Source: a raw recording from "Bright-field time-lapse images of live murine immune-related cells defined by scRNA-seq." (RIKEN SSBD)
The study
The depositors filmed single live mouse cells in bright field, then isolated each with an automated cell picker and profiled it by single-cell RNA sequencing, which gave its type. One set covers three cell lines (T cell, leukemia, hematopoietic progenitor), imaged as a mixture (inferred from the file name); another covers primary blood mononuclear cells.

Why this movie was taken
It is one of many single-cell recordings made to pair label-free images with a sequencing-based cell type, and was not chosen for any event. This cell was assigned to the hematopoietic progenitor line. Greyscale transmitted light, Nikon Ti2-E, 20x objective, one focal plane; no fluorescent marker, so brightness is optical contrast and depends on focus. 30 frames, 1 min apart, 0 to 29 min. The field is a 32 x 32 µm crop, enlarged 4x (0.08 µm per pixel as shown; original 0.32 µm), with fixed contrast and no averaging. The crop appears re-centred on the cell in each frame (inferred), so travel across the dish cannot be read. No treatment or control is recorded; medium, temperature and substrate are unknown.

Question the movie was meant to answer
The record states no specific question; what do the outline, size and internal texture of this cell look like over 29 min, and do they change?

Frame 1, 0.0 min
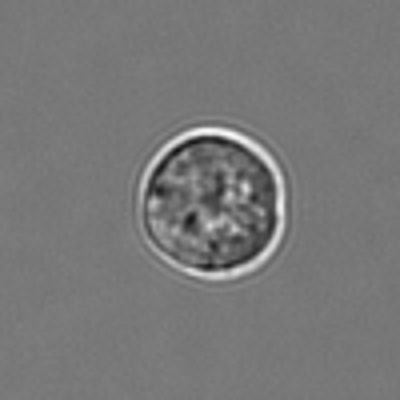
This hematopoietic progenitor is resting as a rounded, unpolarised cell, with cortical tension apparently dominating its shape. Its outline is nearly circular, about 12 µm across at the outer edge of its rim and slightly flattened along one side, and it has no lamellipodium, uropod or bleb. In blood-lineage cells generally, a thin actomyosin cortex under the plasma membrane pulls a weakly attached cell toward a sphere, and local actin assembly or loosening of the cortex pushes out protrusions. Progenitor lines usually have a large nucleus within a fairly thin layer of cytoplasm rich in ribosomes and mitochondria, and they grow in suspension.

Without a label, contrast comes from refractive index and focus. The sharp, continuous rim fits an intact membrane around a cell denser than the medium. A dark line about 0.5 µm thick follows most of the rim even in this smooth state, so a thin dark band alone is an optical fringe and no sign of a bleb. Inside, the coarse mottling probably mixes mitochondria, vesicles or granules with chromatin and nucleoli, but I cannot draw a nuclear boundary or name any single spot. I see no cleavage furrow or obvious metaphase plate, so interphase is likely but unproven.

The recording asks how stable this cell's size, outline and internal texture are over 29 min, as a label-free counterpart to its transcriptome. A single frame cannot show whether the organelles are moving, and the re-centred crop hides migration.

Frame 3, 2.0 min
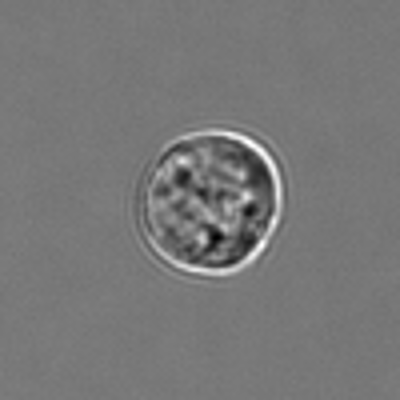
The progenitor's cortex is making small, shifting deformations while the cell's projected size changes little. Its outline stays about 11.5 to 12 µm in mean width, but one flank flattens by 1 min, making the cell slightly angular. By 2 min that flank has rounded again and a shallower flat appears farther around the same side. This probably reflects local variation in actomyosin tension, and no lasting front, rear or bleb follows. Rolling alone fits poorly within the image plane, because the flat shifts one way and then back; tumbling out of plane remains possible.

The interior changes more than the edge. Much of the mottling is rearranged within the first minute, and although a few dark and bright patches may persist from 1 to 2 min, the overall pattern matches no better than chance. Motor-driven organelle transport and cytoplasmic stirring could do this, but so could tumbling. The rim is faint along one flank in both frames, which is more likely uneven light, tilt or focus than a change in the cell. "Resting" in my first note was too static for this outline.

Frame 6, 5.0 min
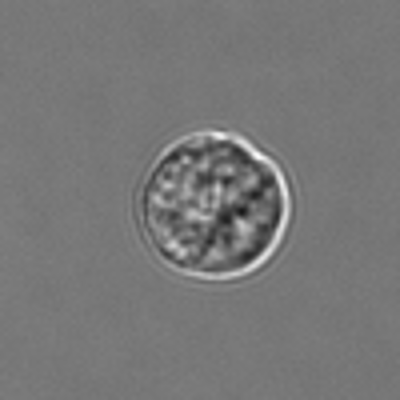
The progenitor's cortex keeps making shallow local dents, mostly along one half of the cell, without distorting the cell as a whole. By 3 min two flanks there have flattened, and at 4 min the outline is faceted. By 5 min one flank has rounded out again while the other has sharpened into a small notch beside a broad, convex shoulder. Local actomyosin contraction could pull in the notch, or cytoplasmic pressure could push out the shoulder where the cortex is weaker, as in a low bleb. I cannot separate these, and there is still no polarised front. With no matching indentation opposite, a cleavage furrow is unlikely.

The cell remains close to a circle about 12 µm across at 4 and 5 min, so tension still dominates its overall shape and no spreading is evident.

The interior keeps remixing: a compact dark body beside the flattened flank at 3 min cannot be followed with confidence, and by 5 min dark patches line up obliquely, perhaps as clustered organelles or a surface fold. Tumbling or refocusing may contribute.

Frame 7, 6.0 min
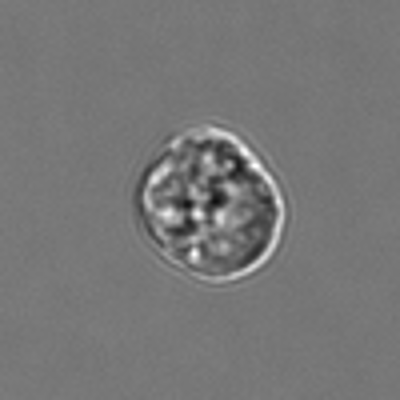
The progenitor's cortex has pulled the notch out within one minute and moved its deformation to both sides of one end, in the cell's strongest distortion so far. The notched flank is now a long, nearly straight edge and the shoulder beside it has subsided, while the flank across from it has flattened with a slight dip, leaving a blunt, tapered end between them. The cell is longer than wide by about 15 to 20%, roughly 12.5 by 10.5 to 11 µm. In other cells, a bleb retracts over 1 to 2 min as actin and myosin rebuild under its membrane (PMC4632591). That could apply here, but so could relaxation of a local contraction. Losing the notch further weakens the furrow reading, and one frame of taper does not establish polarity.

Along the newly flattened flank the rim breaks into a bright inner arc and a darker outer edge. This side of the rim was already faint in most earlier frames, so light or focus explains the split at least as well as a fold or thin bulge.

The oblique dark row has gone, so it was not a lasting structure. Strong bright and dark spots now crowd one half, and the other looks smoother, possibly organelles beside the nucleus, although tumbling or refocusing could also produce this.

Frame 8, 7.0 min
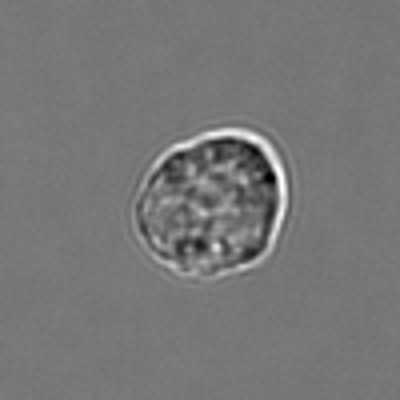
The progenitor's cortex has undone the taper within a minute, so the blunt end at 6 min was a passing shape and not the start of a front-rear axis. The long straight flank now bows outward as a broad shoulder, a shallow dip sits where this shoulder meets the neighbouring flank, and the cell has flattened on the side below the shoulder. The cell is still oval, about 13 by 11.5 µm, but its long axis now runs through the shoulder instead of the former tapered end. It therefore seems to be redistributing its shape, probably as contraction weakens in one patch of cortex and strengthens in another. The dip has no partner opposite, so a furrow remains unlikely.

The split rim at the flank beside the dip has become one continuous edge, which fits that edge coming into focus or a shallow fold smoothing out.

The crowded and smooth halves have given way to finer, more even mottling, with strong spots mostly near the edge. This weakens my suggestion of organelles beside the nucleus. The thicker rim along the shoulder suggests that tilt or a focus shift contributed.

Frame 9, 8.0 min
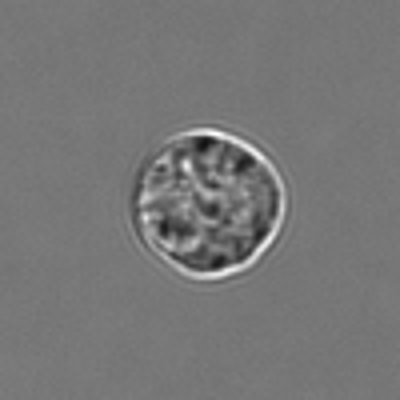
The progenitor's cortex has rounded the cell up again: the dip beside the shoulder has filled within a minute, and the shoulder has subsided into a gently sloping flank. Shallow flats and one slight inflection remain on the opposite side, while the longest dimension falls from about 13 to 12.5 µm. Return toward a near-circle after the notch, taper and shoulder suggests that cortical tension keeps restoring the rounded state after local disturbances, probably as actomyosin is rebuilt or relaxes patch by patch. The dip's loss again argues against a furrow.

The interior has switched from fine, even mottling to coarser texture, with discrete dark patches mostly near the cortex and a curved bright line running inward beside a dark central body. The line could be a surface fold, a nuclear margin or aligned organelles; one frame cannot decide. The rim is again faint along the flank where it was faint in most earlier frames, with bright spots just inside. A dimming that keeps to one side while the rest of the cell changes points to light or focus, which may also add to this remixing.

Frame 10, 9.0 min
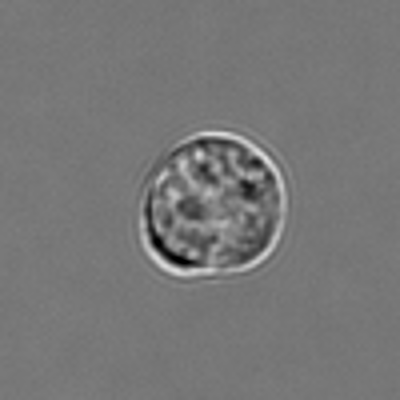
The progenitor has probably pushed out a broad, low bleb along one flank. The sloping edge there at 8 min now bows outward, and a smooth dark crescent, about 7 µm long and up to 1 µm thick, separates the rim from the mottled interior. A dark line about half that thick runs under much of the rim even when the cell is smooth, so it is the extra thickness, the missing texture and the outward bulge together that count. In other cells, a bleb forms when cytoplasmic pressure lifts the membrane off a weakened or detached cortex; actin-free cytoplasm fills the gap first (PMC9337749), while the old cortex holds organelles back. The shallow dip at one end could mark the bleb's edge. Tilt or focus could exaggerate the darkness, but the bulge supports a real shape change. Nothing yet makes this flank a stable front.

This makes a bleb more plausible for the 5 min shoulder too, and shows that the rounding at 8 min was only a pause.

The other flanks stay smoothly rounded and overall width is little changed. Inside, the dark patches have rearranged again; a short oblique bright line may be the earlier curved one, but I cannot confirm that.

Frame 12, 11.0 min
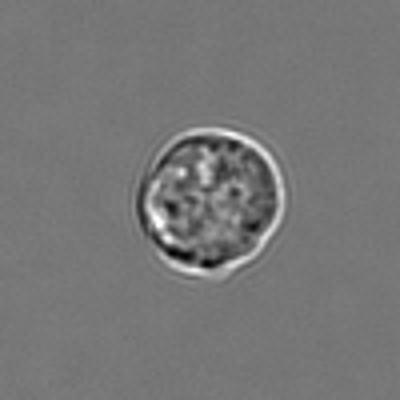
The progenitor has drawn its broad bulge back in and then deformed neighbouring stretches of cortex, as expected if it blebs repeatedly without polarising. By 10 min the bulge has blended into a smooth oval about 12 by 11 µm, and its dark crescent has shortened from about 7 to 4 µm. In other cells, a bleb expands for 10 to 30 s, then actin reforms under its membrane and the bleb is drawn in over 1 to 2 min (PMC4632591), so this timing supports the bleb reading, though tilt could also shorten the crescent.

By 11 min the cell is rounder again. The flank next to the old bulge carries a thin outer band over a bright inner arc. Membrane lifting off the old cortex could do this, but the rim has been faint on this side in most frames, so focus or light is at least as likely. The crescent has broken into dark patches, and just beyond them a small bump, under 1 µm high, projects beside a flattened flank. Pressure at a weak cortical spot could push out the bump while contraction flattens its neighbour.

The interior has rearranged again, with no spot I can follow.

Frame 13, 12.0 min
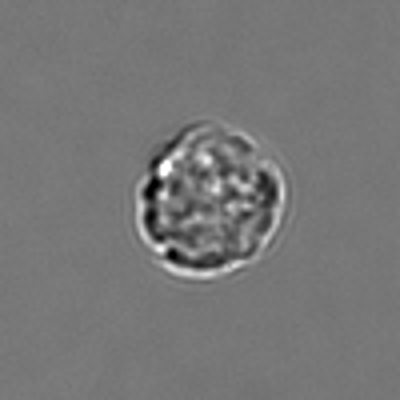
The progenitor's cortex is now deforming at several places at once, so its near-circular outline has become a ring of low lobes separated by shallow dips. Multiple weak patches of cortex probably bulge under pressure while the stretches between them stay anchored or contract. The flank that had a split rim at 11 min is now a lobe with a bright outer edge over beaded dark patches. A split rim appears instead on the neighbouring flank, outside the side where the rim is usually faint, so lifted or folded membrane is more plausible there than it was at 11 min. The broken crescent has become a smooth dark band about 5 µm long under another lobe, and the small bump beside it has gone.

Two dips flank a domed end, but other dips elsewhere favour lobing over a cleavage furrow. Stress or early apoptosis can also cause widespread blebbing; I see no obvious shrinkage or fragmentation to support that. The rim fades at one dip, so some membrane may lie out of focus, and interior spots remain untraceable.

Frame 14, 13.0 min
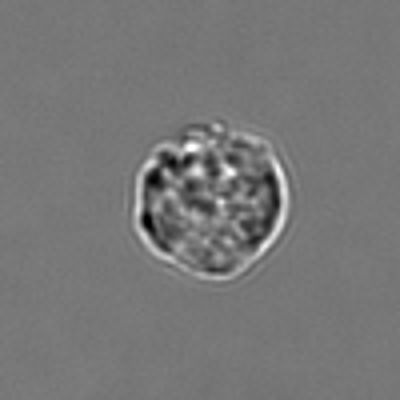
The progenitor has smoothed most of its cortex and concentrated the deformation at one end, so the lobing around its whole edge, seen only at 12 min, lasted less than two minutes. The dip where the rim had faded is now a continuous, bowed flank over a dark band about 5 µm long. The lobe opposite the disturbed end has lost most of its dark band (about 5 to 2 µm) and become a blunt tip between straightened flanks, as expected if the cortex is pulling that bulge in.

The domed end has broken into a roughly 4 µm patch of small folds and knobs, about 1 µm each, beside a notch and a small new lobe. In other cells, membrane can wrinkle as a bleb retracts (PMC4632591), which could explain this patch; clustered small blebs or ruffles are alternatives. It is too brief to call a uropod, and stress remains possible, though the rest of the rim is intact. Losing one of the paired dips further weakens the furrow reading. Interior spots have again rearranged beyond tracking.

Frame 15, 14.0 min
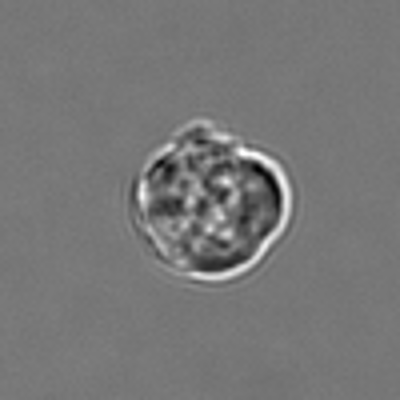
The progenitor has reorganised the crumpled end into one small cap while other stretches of its cortex bulge again. The folds and knobs have become a continuous dome about 3 µm wide and 1 µm high, containing fine dark texture, and the neighbouring notch and lobe have smoothed away. Crumpled membrane reinflating as a small bleb, or the folds merging as a ruffle, could produce this. A disturbance has now occupied this end for two frames, too briefly to call it a uropod.

One flank bows out over a thick dark crescent about 4 to 5 µm long, and a shallow dip separates it from the lobe opposite the cap. That lobe has broadened, its dark band growing from about 2 to 4 µm, so the retraction I inferred at 13 min did not continue. On the other flank the dark band has given way to a split rim, but this is again the side where the rim is usually faint, so I do not read it as membrane lifting. Interior spots remain untraceable.

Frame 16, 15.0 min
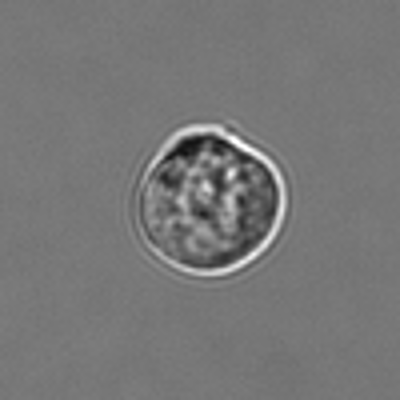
The progenitor has drawn most of its cortex back to a smooth round, leaving one broad, low bulge at the end that carried the cap. The flank bulge and its dark crescent have gone, the dip beside the opposite lobe has filled, and that lobe's band has faded. The rim on the usually faint side is again a single thin edge, probably a return to focus.

The cap has widened into a dome over a patchy dark crescent about 5 µm long. Its smooth edge favours a bleb over a ruffle, probably with cytosol filling beneath lifted membrane, although bright texture already reaches into the crescent. A small step where the dome meets a straightened flank may be a leftover fold. This end has stayed disturbed for at least three frames, perhaps because its cortex is weaker, but its changing form does not establish polarity.

The cell's restored continuous rim argues against progressive breakdown. The mottling looks weaker in the half away from the dome, but its overall contrast is unchanged, so I infer no general change in the organelles.

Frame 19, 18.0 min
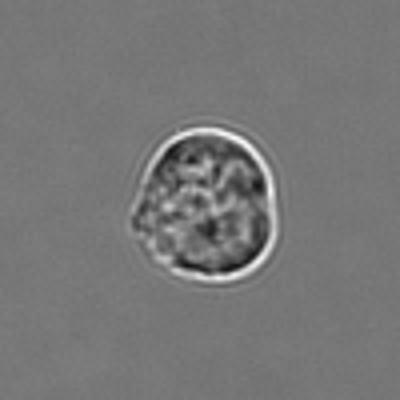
The progenitor has retracted its broad bulge and, after a brief rounding, crumpled a different part of its surface. The dome flattens by 16 min, and at 17 min the cell has its roundest outline so far, about 12 µm across, so its cortex can fully recover after heavy folding. This two-minute decline fits bleb retraction. Because that end then stays smooth, a lasting weak spot there, as I suggested at 15 min, now looks unlikely unless the whole cell turned.

The flank about a quarter-turn away, where the rim is usually faint, is doubled at 16 min and a thin continuous edge at 17 min, which focus alone could explain. By 18 min it has become a ragged stretch about 5 µm long, with a small pointed projection that changes the outline itself. Folding of slack membrane over contracting cortex could explain this, as could ruffles or clustered small blebs.

Meanwhile, the opposite flank straightens and a smooth lobe beside the ragged stretch overlies a thin dark band, perhaps a shallow bleb. The cell is slightly elongated, but one frame does not establish polarity. Strong spots fill only one half of the interior at 17 min while the other looks smooth, and this pattern has gone by 18 min.

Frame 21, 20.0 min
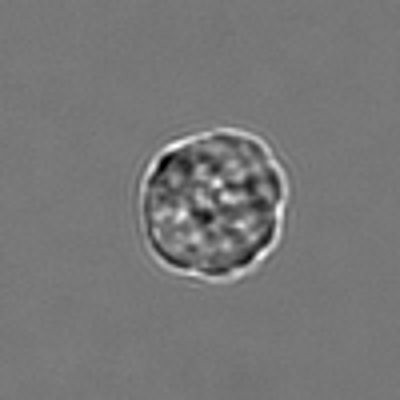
The progenitor has ironed out its crumpled flank within a minute and then spread shallow deformations around much of its edge, again without polarising. By 19 min a smooth bulge replaces the ragged stretch and its pointed projection. A thin dark band about 4 µm long lies beneath the bulge, with a bright inner arc behind it, possibly slack membrane reinflating as a low bleb over older cortex, though this is the side where the rim is often faint or doubled. Such quick smoothing argues against a stable protrusion, but does not separate folds from ruffles or small blebs.

By 20 min that flank is evenly rounded, while the previously straight opposite side carries low lobes separated by small dips, some over dark bands. This resembles the lobed state at 12 min, probably with several weak cortical patches yielding to pressure between anchored or contracting stretches. The cell is a mild oval in both frames, about 13 by 11.5 to 12 µm, but its long axis swings by roughly 70° between them, as a passing shape would and a fixed polarity axis would not. The rim is intact and the cell has not shrunk.

Bright and dark internal spots keep changing. The broad pattern carries over better than usual from 19 to 20 min, but I cannot follow any one spot.

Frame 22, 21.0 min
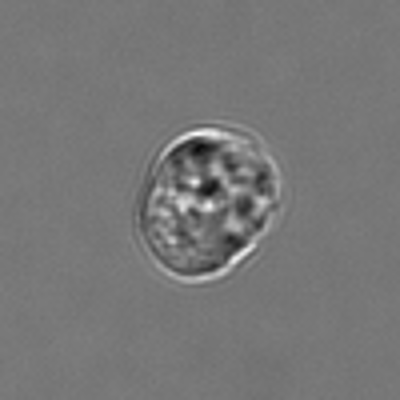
The progenitor has consolidated its scattered lobes into one long flattened flank within a minute, drawing the cell into its most elongated shape so far, about 13 by 10.5 µm. The lobes and dips along that side at 20 min have mostly merged into a nearly straight edge about 6 µm long, with a small step and a slight nick along it. A stretch of cortex contracting together could flatten the lobes and squeeze the cell lengthwise, leaving the step as a fold of slack membrane. As at 12 to 13 min, widespread lobing is brief, which argues against progressive blebbing breakdown.

Across the cell, a smooth dark strip about 4 µm long separates the mottled interior from a faint outer edge. Lifted membrane is possible, but this is the side where the rim is usually faint, and the rim here is dimmer around the whole cell than before, also fading and doubling on the flank beyond the nick. Tilt or defocus could account for both.

The interior is coarse in one half and finer toward the end beside the dark strip, but similar asymmetry at 6 min vanished quickly, so I do not read it as polarity.

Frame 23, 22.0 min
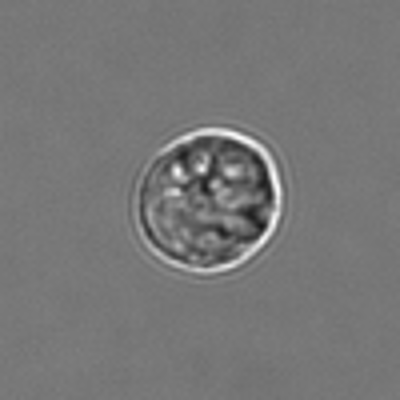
The progenitor has relaxed its flattened flank and largely rounded up within a minute, from about 13 by 10.5 µm to about 12 by 11 µm. The step and nick have gone, and that flank now curves outward beneath a continuous rim, as expected if a local contraction eased and cortical tension evened out the surface. The cell stays slightly oval and slightly straightened elsewhere, so the cortex is not perfectly uniform. The strong elongation at 21 min was therefore another passing shape and not a developing axis.

Across the cell, the smooth dark strip has narrowed to a thin line with a faint bright arc inside it. The sharper rim suggests that focus has returned, so membrane settling back onto the cortex is possible but not needed.

The interior now shows a few compact bright spots in one half and elongated bands, up to about 4 µm long, running toward the formerly flattened flank. The spots could be vesicles or granules, and the bands clustered organelles or folds in the surface above or below; one frame cannot distinguish them.

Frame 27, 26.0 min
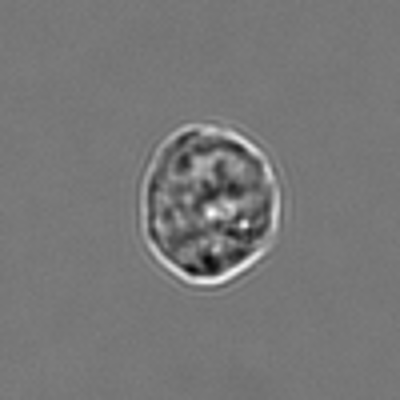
The progenitor's cortex has drawn the cell out again, to about 13 by 11 µm, less strongly than at 21 min. At 23 min one flank flattens beside a nick. By 24 min the nick is gone, but the rim fades farther along that flank, beside a low bulge over a dark crescent about 4 µm long, perhaps a shallow bleb. The crescent is gone by 25 min, when other flanks straighten, and most of the elongation comes in the last minute. Two straight flanks, each about 4 to 5 µm, now converge on a blunt end, probably where stretches of cortex contract and squeeze the cell lengthwise. Without paired indentations this is not a furrow, and since the similar taper at 6 min was gone a minute later, polarity is unproven.

The cell is at its smallest in projection at 23 and 24 min, about 11.5 µm in mean width, and reaches about 12 µm by 26 min. It could be flattening or unfolding surface, but focus may contribute.

Inside, dark patches stay clustered near the nicked flank from 23 to 25 min, and the broad pattern matches from 23 to 24 min after a small turn, so "untraceable" was too strong for that region. They could be grouped organelles or folded surface acting as a lens. Dark patches at the blunt end may be the same cluster, shifted by transport or rotation.

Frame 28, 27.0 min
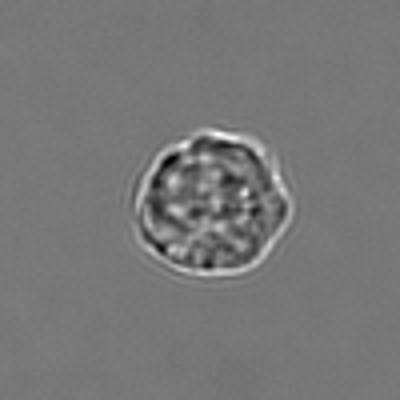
The progenitor has given up its lengthwise squeeze within a minute, and its cortex now bulges in two neighbouring places. The blunt end has widened into a smooth, broad curve, and the longest dimension, still about 13 µm, probably lies roughly a quarter-turn from its position at 26 min. A simple in-plane roll fits poorly, because the new tip is paler and finer inside than the dark-patched end it would have to be. The elongation was therefore another passing shape, not polarity.

The tip and a low lobe beside it, with a step at its far edge and a dark band about 5 to 6 µm long beneath, are probably shallow blebs filled mostly with cytosol. Their outward curves are better evidence than the band, since a thin dark line follows much of the rim at all times. Between them the rim fades and doubles at a shallow dip, where membrane may stay anchored or fold, though focus could contribute. No matching dip opposite suggests a furrow.

The dark cluster at the former blunt end has shrunk to one small patch, so a lasting organelle group there looks less likely. One compact bright spot may persist, displaced about 2.5 µm.

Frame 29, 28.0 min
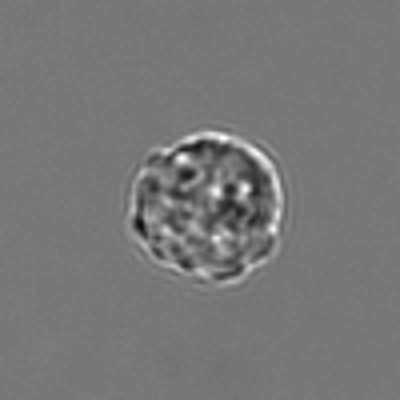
The progenitor's cortex has switched which half is disturbed. The pale tip, the dip beside it and the neighbouring lobe have merged into one smooth arc with a continuous rim, as expected if those shallow blebs were pulled in. The half that was mostly smooth at 27 min now carries a chain of low lobes. Two of them overlie separate dark bands about 2 µm long, and a small bump about 1.5 µm wide sits at the far end of the chain. Several weak patches probably bulge between anchored stretches, as at 12 and 20 min; small folds of slack membrane are an alternative. A half-turn could also relocate the activity.

A compact bright spot stays almost where it was, which weakly argues against a large rotation if it is the same spot, though the interior as a whole matches no better than chance. A dark body about 1 µm across, partly ringed by a bright margin, could be a vesicle or a focus effect. The cell has not shrunk: its mean width is now about 12.4 µm, having risen each minute since 24 min.

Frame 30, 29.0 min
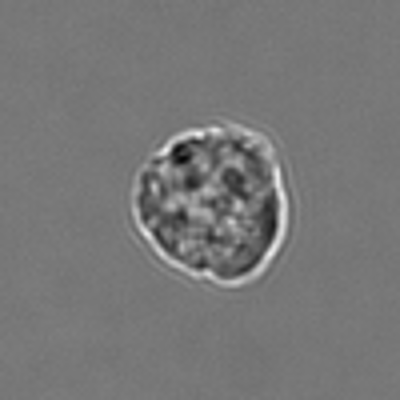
The progenitor's chain of lobes has given way to two broad domains: a nearly straight flank about 6 to 7 µm long, and a smooth bulge over a dark crescent of about 7 µm, meeting at a small nick. Neighbouring blebs may have joined and filled with cytosol on one side while contracting cortex flattened the other, leaving membrane anchored or folded at the nick; new blebs could equally have replaced the old ones between frames. The arc that was smooth at 28 min now has a pale, doubled rim for about 4 to 5 µm, perhaps lifted membrane or an out-of-focus fold. With no clear partner opposite the nick, a furrow remains unlikely.

A dark body may persist within 1 µm, but its bright margin has gone, favouring a focus effect. A bright spot beside it has given way to a dark one, which also suggests tilt or refocusing.

Over 29 min the outline kept changing without lasting polarity, division or breakdown. The cell ends with its largest projection of the recording, about 12.8 µm in mean width, against about 12.2 µm at the start and 11.5 µm at 23 to 24 min. Its projected area has risen by about a fifth since 24 min. One plane cannot separate flattening or unfolding surface from swelling or focus.

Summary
This hematopoietic progenitor balances cortical tension, which rounds it up, against internal pressure, which probably pushes membrane outward where the cortex is weak. It began nearly circular, with shallow flats and a small notch by 5 min; strong distortion began with a taper at 6 min. A broad bulge over a thick, smooth dark crescent at 9 min, largely gone by 11 min, is the best evidence for a bleb. In other cells, a bleb grows within tens of seconds as membrane lifts off the cortex, and rebuilt actomyosin draws it back over 1 to 2 min (PMC9337749, PMC4632591).

Low lobes appeared around much of the edge at 12 min and part of it at 20 and 28 min. Folds crumpled one end at 13 min, became a cap at 14 min and a dome at 15 min, and subsided by 17 min, when the cell was as round as at the start. Another flank crumpled at 18 min. Elongation at 6 to 7, 19 to 21 and 26 min was brief, strongest at 21 min (about 13 by 10.5 µm), and its axis turned. At 29 min a straight flank met a bulge at a nick. I saw no lasting polarity, division or breakdown.

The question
The movie answers this partly. The outline clearly changes: compare the near-circle at 0 min with the capped cell at 14 min, the oval at 21 min and the nicked cell at 29 min. Most deformations last one to three frames. Because blebs can come and go within a minute, shapes in successive frames need not be the same bleb.

Size changes modestly. Mean width is about 12.2 µm at 0 min, 11.5 µm at 23 to 24 min and 12.8 µm at 29 min, with projected area rising about a fifth over the last 5 min. Blebbing cells generally keep their volume (PMC9337749), so flattening or unfolding surface is likelier than growth, but focus could contribute and volume cannot be measured.

The mottled texture usually keeps no detectable likeness to itself after a minute, even allowing for in-plane rotation. A T cell from the same dataset kept a bright inclusion recognisable for 29 min, so the method can follow a persistent structure. Here the contents move, the cell tumbles, or focus shifts; one unlabelled plane cannot separate these or identify the nucleus.

The rim is faintest on the same side in nearly every frame, which suggests uneven light or focus. Split rims there are weak evidence for lifted membrane.

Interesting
1. Deformation moves around the cortex without settling into a front, and no consistent direction of travel is detectable at one frame per minute. Contraction of a rebuilt cortex can retract a bleb or drive a consecutive one (PMC9337749), which might happen here between frames. Confidence is moderate for blebbing and low for travel. Membrane and actin reporters imaged every few seconds, with and without myosin inhibition, would test it.

2. The first 6 min were quieter than most of what followed. The cell might be responding to settling, temperature or light. Of two other progenitors viewed, one was angular from its first frame and soon strongly lobed, while the other became irregular only later, so a quiet start is not general. Confidence is low. Varying the wait before imaging and the light dose, with a viability dye and an apoptosis marker, would separate these from early stress.

3. Internal patches usually lose their identity within a minute, yet the pattern partly carried over from 19 to 20 min, and a dark cluster stayed near one flank from 23 to 25 min. The cluster could be organelles held by the cortex, or a surface fold. Confidence is low. Nuclear and mitochondrial dyes in fast z-stacks, with surface beads reporting rotation, would distinguish these.

